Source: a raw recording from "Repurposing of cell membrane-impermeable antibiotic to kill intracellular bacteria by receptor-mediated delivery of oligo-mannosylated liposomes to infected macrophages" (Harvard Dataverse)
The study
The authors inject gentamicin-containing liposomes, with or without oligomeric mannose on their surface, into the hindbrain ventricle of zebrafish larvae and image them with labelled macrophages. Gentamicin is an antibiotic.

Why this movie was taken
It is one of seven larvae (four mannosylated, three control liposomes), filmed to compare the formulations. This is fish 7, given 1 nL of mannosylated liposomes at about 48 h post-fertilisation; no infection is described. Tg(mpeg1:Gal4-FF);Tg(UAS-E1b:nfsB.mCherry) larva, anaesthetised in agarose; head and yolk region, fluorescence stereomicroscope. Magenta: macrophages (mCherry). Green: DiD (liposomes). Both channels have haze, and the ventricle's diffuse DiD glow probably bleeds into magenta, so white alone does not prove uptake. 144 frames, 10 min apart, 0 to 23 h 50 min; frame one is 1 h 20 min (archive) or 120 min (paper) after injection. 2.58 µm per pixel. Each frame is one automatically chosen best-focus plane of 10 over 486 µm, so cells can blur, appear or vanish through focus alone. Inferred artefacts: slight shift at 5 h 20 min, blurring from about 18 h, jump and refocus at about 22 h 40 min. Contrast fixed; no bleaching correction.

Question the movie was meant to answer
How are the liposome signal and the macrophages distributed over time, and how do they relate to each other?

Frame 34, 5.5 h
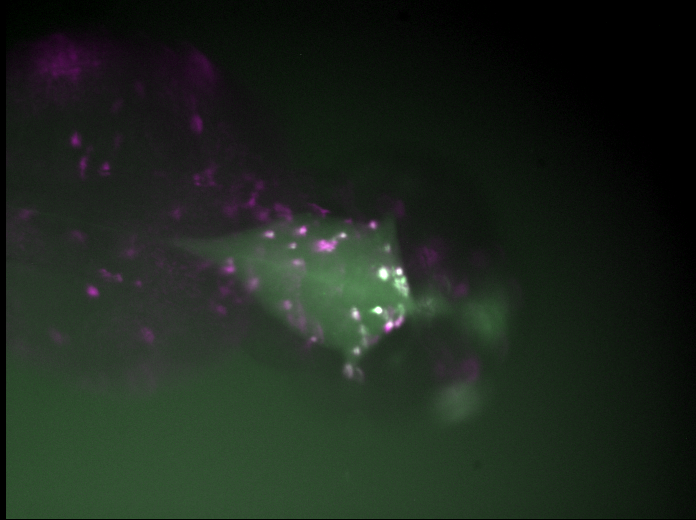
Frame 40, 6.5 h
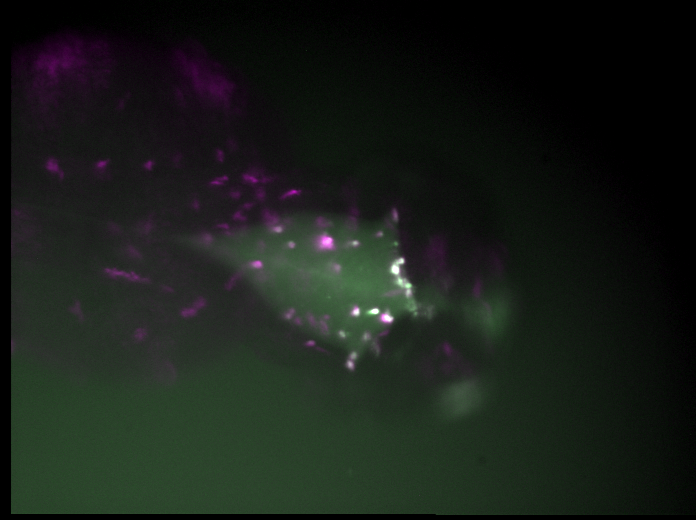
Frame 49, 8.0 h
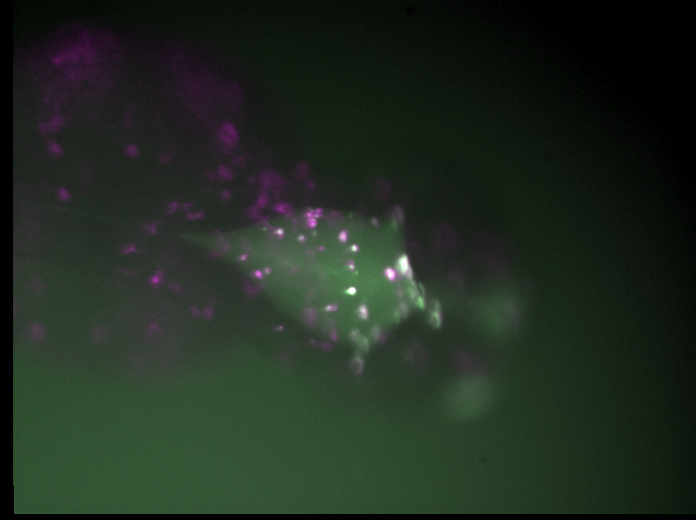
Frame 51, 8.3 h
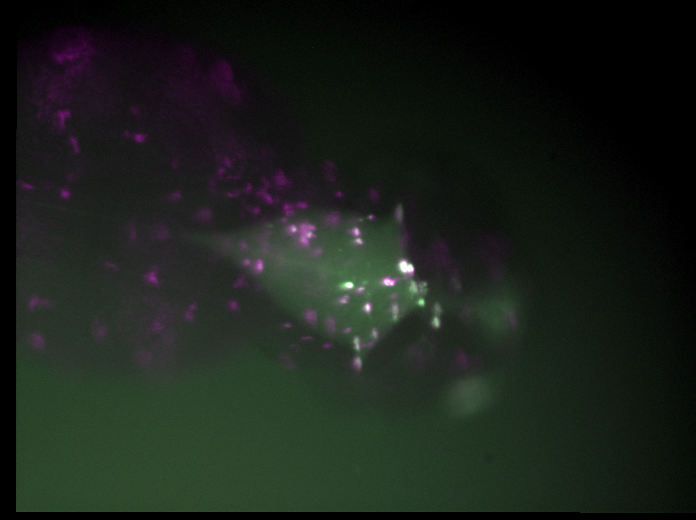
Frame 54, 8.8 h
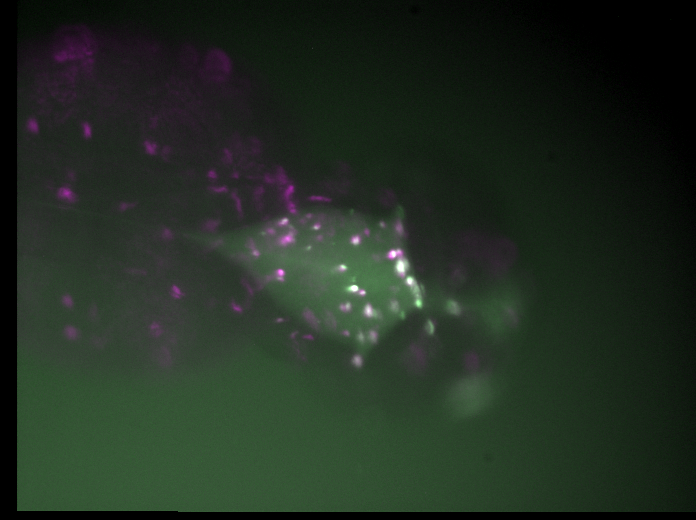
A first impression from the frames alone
DiD-rich, mCherry-weak bodies spread rostrally, roughly along the forked midbrain spaces that held dye at the start. Seen: bodies with strong DiD and weak mCherry appear beyond the apex from about 4.7 h. One sits for hours on the lateral-corner side (about 8-13 h). Many fan out after 15.5 h, and discrete ones are still there in focus at 22.7-23.8 h. After allowing for the drift of the fish, several lie near the narrow forked slits that glowed at 0.0 h and then faded. Known: flow in other larvae of 51-54 h runs mainly from the diencephalic ventricle into the hindbrain, and macrophages normally colonise the midbrain around this age to become microglia. Inference: loaded phagocytes may be crawling rostrally along the collapsed or cleared tectal ventricle, or entering tectal tissue as microglial precursors and taking liposomes with them. Weak mCherry leaves neutrophils, reporter-silenced macrophages, DiD-labelled lining cells and free aggregates open.

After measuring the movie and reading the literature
Liposome-bright bodies follow the early midbrain dye outline
In one zebrafish larva, hours after liposomes were injected into the hindbrain cavity, bright liposome-carrying bodies (probably macrophages, though this is untested) appeared mainly along the outline of the narrow midbrain spaces that had held the dye at the start; whether they crawled there through the brain's cavities is not shown.

What could not be tested comes first. Depth, cell type beyond mCherry, and hindbrain origin need z stacks and markers that this movie lacks. The geometry test is also not specific by itself: control fish 2 passes it with beads that have the colour of dye alone.

At 2 dpf the hindbrain ventricle opens through a narrow neck into the midbrain ventricle. In fish 7 at frame 1 dye fills the hindbrain diamond, a midline stalk and two thin lateral arms. It fades over about 5 h, while cells at the front edge of the hindbrain become bright with DiD.

From frame 29 DiD-rich bodies stand just outside the apex. Some extend along the stalk; another lies along the lower arm. One body was followed for long, displaced about 148 um between frames 46 and 76 on two landmarks, with a possible exchange of identity. After frame 84 a cluster at the neck fans out, and 7-12 bodies are detected per frame at 137-144.

Registered to the hindbrain, 77% of 355 DiD-positive detections lie within 3 px of the early dye outline, against 31% of area and 17% of 292 mCherry-only detections; 1% of rigid shifts do as well. Away from the stalk the figures are 67% of 73, 16% and 14%, but only 56% of 43 after frame 86, when the lens also disagrees by up to 12 px. These are repeated detections of few bodies in one projected plane.

The first reader's 'mCherry-weak' is only modestly true. Red-to-green (0.81-0.91) exceeds slit-dye bleed-through (0.54), against 1.03 at the hindbrain edge. Yet the blurred eye spot gives 0.81, so the ratio suggests mCherry without proving it.

Fish 6 repeats the pattern: 62% of 512 against 7% of 419. Fish 4 and 5 resemble it by eye only; control fish 1 has one body.

Best reading, about 50%: loaded macrophages move forward along the midbrain ventricular spaces. Main rival, about 25%: macrophages entered locally and ate dye left there. The outline match is seen; route, crawling and fate are untested.

The record does not mention this; the paper could not be read. The nearest paper opened shows ventricular macrophages crossing ventricular walls in mouse. Zebrafish precursors are described as entering the tectum from the periphery. A ventricular path in zebrafish was not found in my limited search. Confocal stacks with a lining marker and photoconverted hindbrain macrophages would decide it.

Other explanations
(1) Macrophages that entered the midbrain locally and took up residual dye in the slits: about 25%. For: dye was in the slits from the start and unloaded mCherry cells surround them. Against: outward order from the apex and already bright bodies at the junction.
(2) Residual dye or aggregates in closing slits: about 12% for fish 7 and the main reading for fish 2. For: one early lower-arm detection has R/G 0.51 and 7-15% of detections lie below 0.6. Against: most R/G values above bleed-through, and displacement of one body.
(3) Neutrophils, dye-labelled lining cells or reporter-silenced macrophages: about 8%. No marker separates these; the eye spot's R/G of 0.81 shows that colour alone cannot.
(4) Loaded cells already in tectal tissue or in layers above or below the slit: about 5% as the main account; not excluded, especially after f98.

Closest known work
Nearest that I opened: PMC7758622 (by passages). Mouse intracerebroventricular macrophages arrive from E10.5, cluster at the fourth-ventricle roof and can cross ventricular walls in slices. Same: macrophages living in the ventricle. Left as new: injected cargo in DiD-loaded bodies lying along the midbrain ventricular outline of a live zebrafish.
PMC4362343 (by passages): rat ventricular macrophages or microglia appear to cross the ependyma after intraventricular neuraminidase.
PMC9386030 (by passages): zebrafish precursors enter the tectum by lateral and ventral peripheral routes; the passages read mention no ventricular route.
PMC4992281 (by passages): bacteria given in the zebrafish hindbrain ventricle outline the ventricular contours and phagocytes come to the site. Differs: infection.
PMC548677 (not opened; title and abstract opening): mouse subventricular microglia, intraventricular rhodamine dye; title reports long-distance migration.
PMC4915066 (not opened; abstract opening): CSF movement between ventricles at 51-54 hpf.

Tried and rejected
Phase-correlation registration drifted and was rejected, replaced by hindbrain-outline NCC checked against the lens. Automatic tracking of a stalk body was lost after f56 (R/G falls to 0.36); its later separations are not used. Before that, f48-f56, it and the lower-arm body separate from 12 to 40 px, which speaks against bodies moving together. Slit overlap alone was rejected as proof of cells (fish 2). Best-focus choice, drift and haze: focus selection can make bodies appear or vanish, so the rise in counts may be partly optical, and projection can place bodies at another depth onto the slit outline. It would not readily explain why DiD+ bodies but not mCherry-only cells fall on it. The outline was averaged over frames 1-8, before the bodies tested (f38-110), so averaging did not create the match. Frames 111-136 were left out as blurred. No mannose-versus-control comparison is made.

